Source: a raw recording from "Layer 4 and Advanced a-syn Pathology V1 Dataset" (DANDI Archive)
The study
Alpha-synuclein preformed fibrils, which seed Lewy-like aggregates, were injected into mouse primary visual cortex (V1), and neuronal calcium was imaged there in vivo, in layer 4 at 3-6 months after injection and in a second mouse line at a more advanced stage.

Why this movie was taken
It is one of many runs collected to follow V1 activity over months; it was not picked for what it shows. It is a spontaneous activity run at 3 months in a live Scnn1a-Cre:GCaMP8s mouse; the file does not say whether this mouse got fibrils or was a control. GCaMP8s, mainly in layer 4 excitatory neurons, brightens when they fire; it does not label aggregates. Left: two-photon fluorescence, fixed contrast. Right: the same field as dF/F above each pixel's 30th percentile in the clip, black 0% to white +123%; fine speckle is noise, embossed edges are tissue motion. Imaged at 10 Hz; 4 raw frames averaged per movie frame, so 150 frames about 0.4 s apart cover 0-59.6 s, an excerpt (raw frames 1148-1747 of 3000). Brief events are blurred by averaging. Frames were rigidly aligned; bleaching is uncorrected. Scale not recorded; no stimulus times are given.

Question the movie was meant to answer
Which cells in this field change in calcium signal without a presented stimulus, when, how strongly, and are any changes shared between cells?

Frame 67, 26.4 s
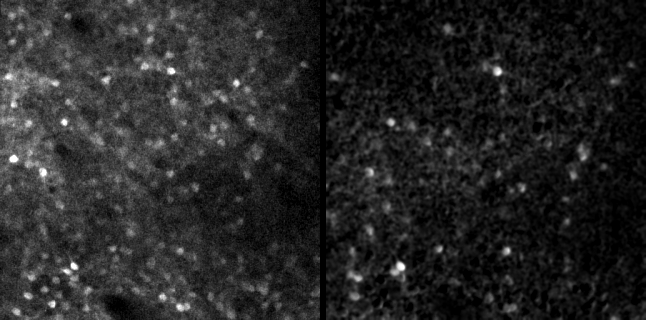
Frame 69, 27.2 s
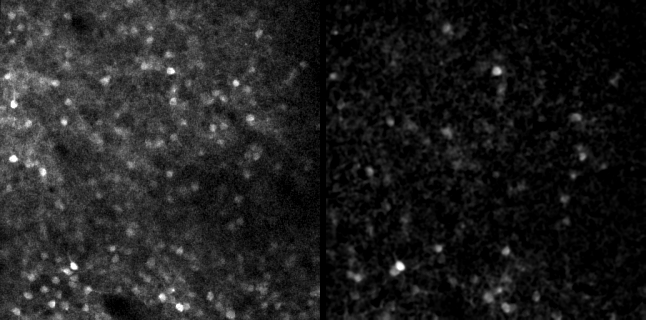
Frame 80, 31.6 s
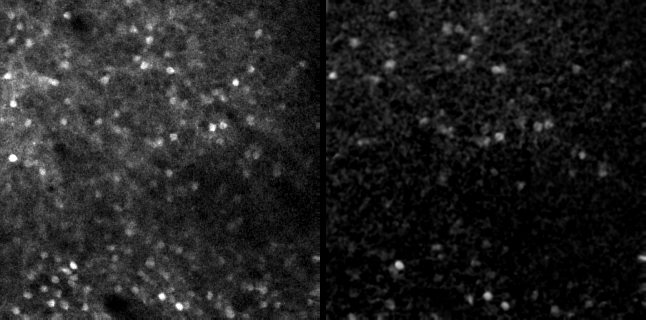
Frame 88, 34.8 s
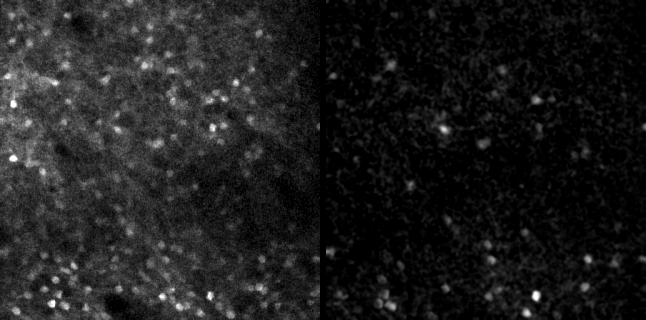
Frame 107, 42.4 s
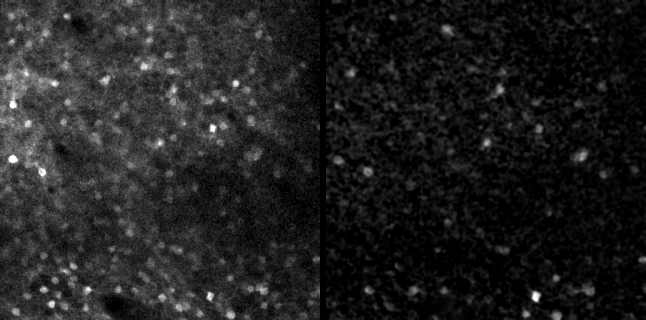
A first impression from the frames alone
Separated trio bursts together near 43 and 55 s, but the lateral member also has an earlier event without its partners. The same lateral soma and two lower-band somata are strong together near 44 s and again at 54.8-56.8 s. A soma at the lateral cell's position, within small alignment error, is also moderately raised at 26.4-28.8 s. The two lower-band partners are not evident then, so the notes' statement that it first appeared at 42.4 s is probably wrong. One lower-band member also fires alone at 34.8 s. The trio may therefore be a state-dependent ensemble, joining only late in the clip, or two chance overlaps of long bursts.

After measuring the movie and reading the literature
Three cells overlap twice, not a proven ensemble
Three widely spaced neurons in mouse visual cortex are bright together at about 43 and 55 seconds, but two overlaps in one minute do not show that they form a group of their own, and one supposedly absent partner was mildly active during the earlier solo event.

The test that would decide this, counting joint and solo events over all 3000 raw frames with behaviour recorded, could not be run. What follows rests on one minute and two joint events.

The first reader noticed that one neuron at the left of the field (A) and two near its lower edge (B and C) brightened together at about 43 and 55 s, while A had brightened earlier without them. Both joint episodes are real (2 of 2): all three cells rise to mean dF/F of 0.7-1.3, with no matching image shift. A's display is clipped, so its true size is unknown.

The earlier event at 26-29 s also belongs to A. The claim that its partners were absent is only half right: B rises about 1 s after A and stays up until about 30 s, while C is silent. B's "solo" event at 34.8 s likewise follows a small rise in A. So the contrast of solo early and joint late becomes an association of A and B, with C arriving late. A's two late bursts are one long elevation with a dip.

Is this a private ensemble? Pair by pair, the correlations beat chance (p=0.007). But when the best trio among 135 active cells is sought in shuffles that keep burst length, one this good appears about 20% of the time. The similarity is mostly slow: it drops from 0.77 to 0.45 once a straight trend is removed. A and B share four rises, but about as many pairs do so by chance (14 against 10, p=0.13).

Several results go the other way. The field holds 11 trios this tight, against about 0.25 expected from independent cells (p=0.0025), so some shared activity is real. Removing the population mean barely weakens the trio, which argues against a simple field-wide drive. Short-window detrending removes real long events, and my planted control was tighter than the trio, so a loose ensemble could be missed.

I therefore favour overlapping slow elevations, by chance or with a slow influence shared by a subset of cells, and cannot separate the two. Averaging can blur onset order but not make such long events; the short excerpt could make joining look late. Mechanism is untested, and the mouse's treatment is unknown.

The nearest work I opened, PMC8376248, already describes spontaneous visual-cortex ensembles whose members change over days. In a fibril model, correlations rose during whisking but not at rest (PMC8643497). All that would be new is recruitment within a minute in layer 4, which this clip does not establish.

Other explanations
1. Broad state-dependent drive (arousal, running, whisking). FOR: at about 54 s, 24 onsets in a 5-frame window against a mean of 13; 12-18% of active cells rising at frames 136-140 against a median of 6%; field about 10% brighter. AGAINST: at 43 s only 6-9% of cells rise; population-mean regression hardly lowers the trio correlation; in one V1 study, excitatory cells in darkness were largely unresponsive to locomotion, with layer 4 similar to layer 2/3 (PMC5030095). Light conditions and behaviour are not recorded here. This is part of the 35% above.

2. A specific ensemble with A and B paired and C joining late, about 10%. FOR: A and B share 4 rises within 3 frames (A has 7 detected onsets, B has 6); C has 2 matches with each. Shift p=0.048 for this pair alone. AGAINST: 14 pairs in the field match as well or better, against 10.0 expected, p=0.13, and every shuffle contained such a pair; best-trio p=0.20; 2 joint events only; C's main rise lags A and B by about 1 s at the first.

3. Motion or focus artefact, about 10% as a contributor to slow trends, under 3% as the cause of both episodes. FOR: slow decorrelation of the image between blocks and whole-field dips of up to about 20%; focus drift was not measured. AGAINST: shifts at most 0.5 px, A and B rise within a few frames, signals confined to somata, local background subtracted.

4. The 26 s signal is another cell, under 3%. AGAINST: the neighbour at (34,163) stays at or below 0.12 in frames 66-73 and the centroid fits A.

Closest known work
Nearest: PMC8376248 (opened, passages). Spontaneous co-active ensembles in awake mouse visual cortex, about 4.6 per session, tested against shuffles, about half stable and half transient, with members replaced across days. Same: spontaneous visual-cortex co-activity with changing membership. Differs: layer 2/3, GCaMP6, weeks; here three chosen cells in 60 s. What would be new is only a layer 4 trio gaining a member within one minute, which is not established here.

PMC8643497 (opened, passages). Nine months after striatal fibrils, layer 2/3 somatosensory pair correlations rose during whisking, not in stationary epochs, with circular-shift controls. Differs: area, layer, interval; treatment is unknown here.

PMC5030095 (opened, passages). Locomotion modulation of layers 2/3 and 4 in mouse V1; bears on rival 1. Differs: tests behaviour, not trios.

PMC4338011 (not opened, abstract only). Spontaneous pair correlations in V1 rise under anaesthesia.

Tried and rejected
- Uncorrected pair and overlap tests (p=0.007 and 0.002) are reported but not used as proof, because the cells were chosen by eye.
- Frame-difference correlations: A-B 0.17 (shift p=0.03), A-C 0.29 (p=0.007), B-C 0.04 (p=0.26); ranks 2094, 554 and 5264 of 9045 pairs.
- Repeated-onset trio counting exceeds its null (1175 against 392, p=0.01): field-wide, not this trio.
- A planted trio raised the best score from 0.72 to 0.93, but it was tighter than the real one, so power for a loose ensemble is unproven.
- The field's single best trio, a different one, beats chance (0.83, p=0.002-0.005).
- Same-mouse fields could not be matched.
- Processing: averaging 4 raw frames (0.4 s) can hide onset order and blur brief events together but cannot create elevations of many seconds. Excerpting 60 s of a 300 s run can create the "late only" impression and limits the null to two events. The baseline comes from the excerpt itself, and clipping flattens A.

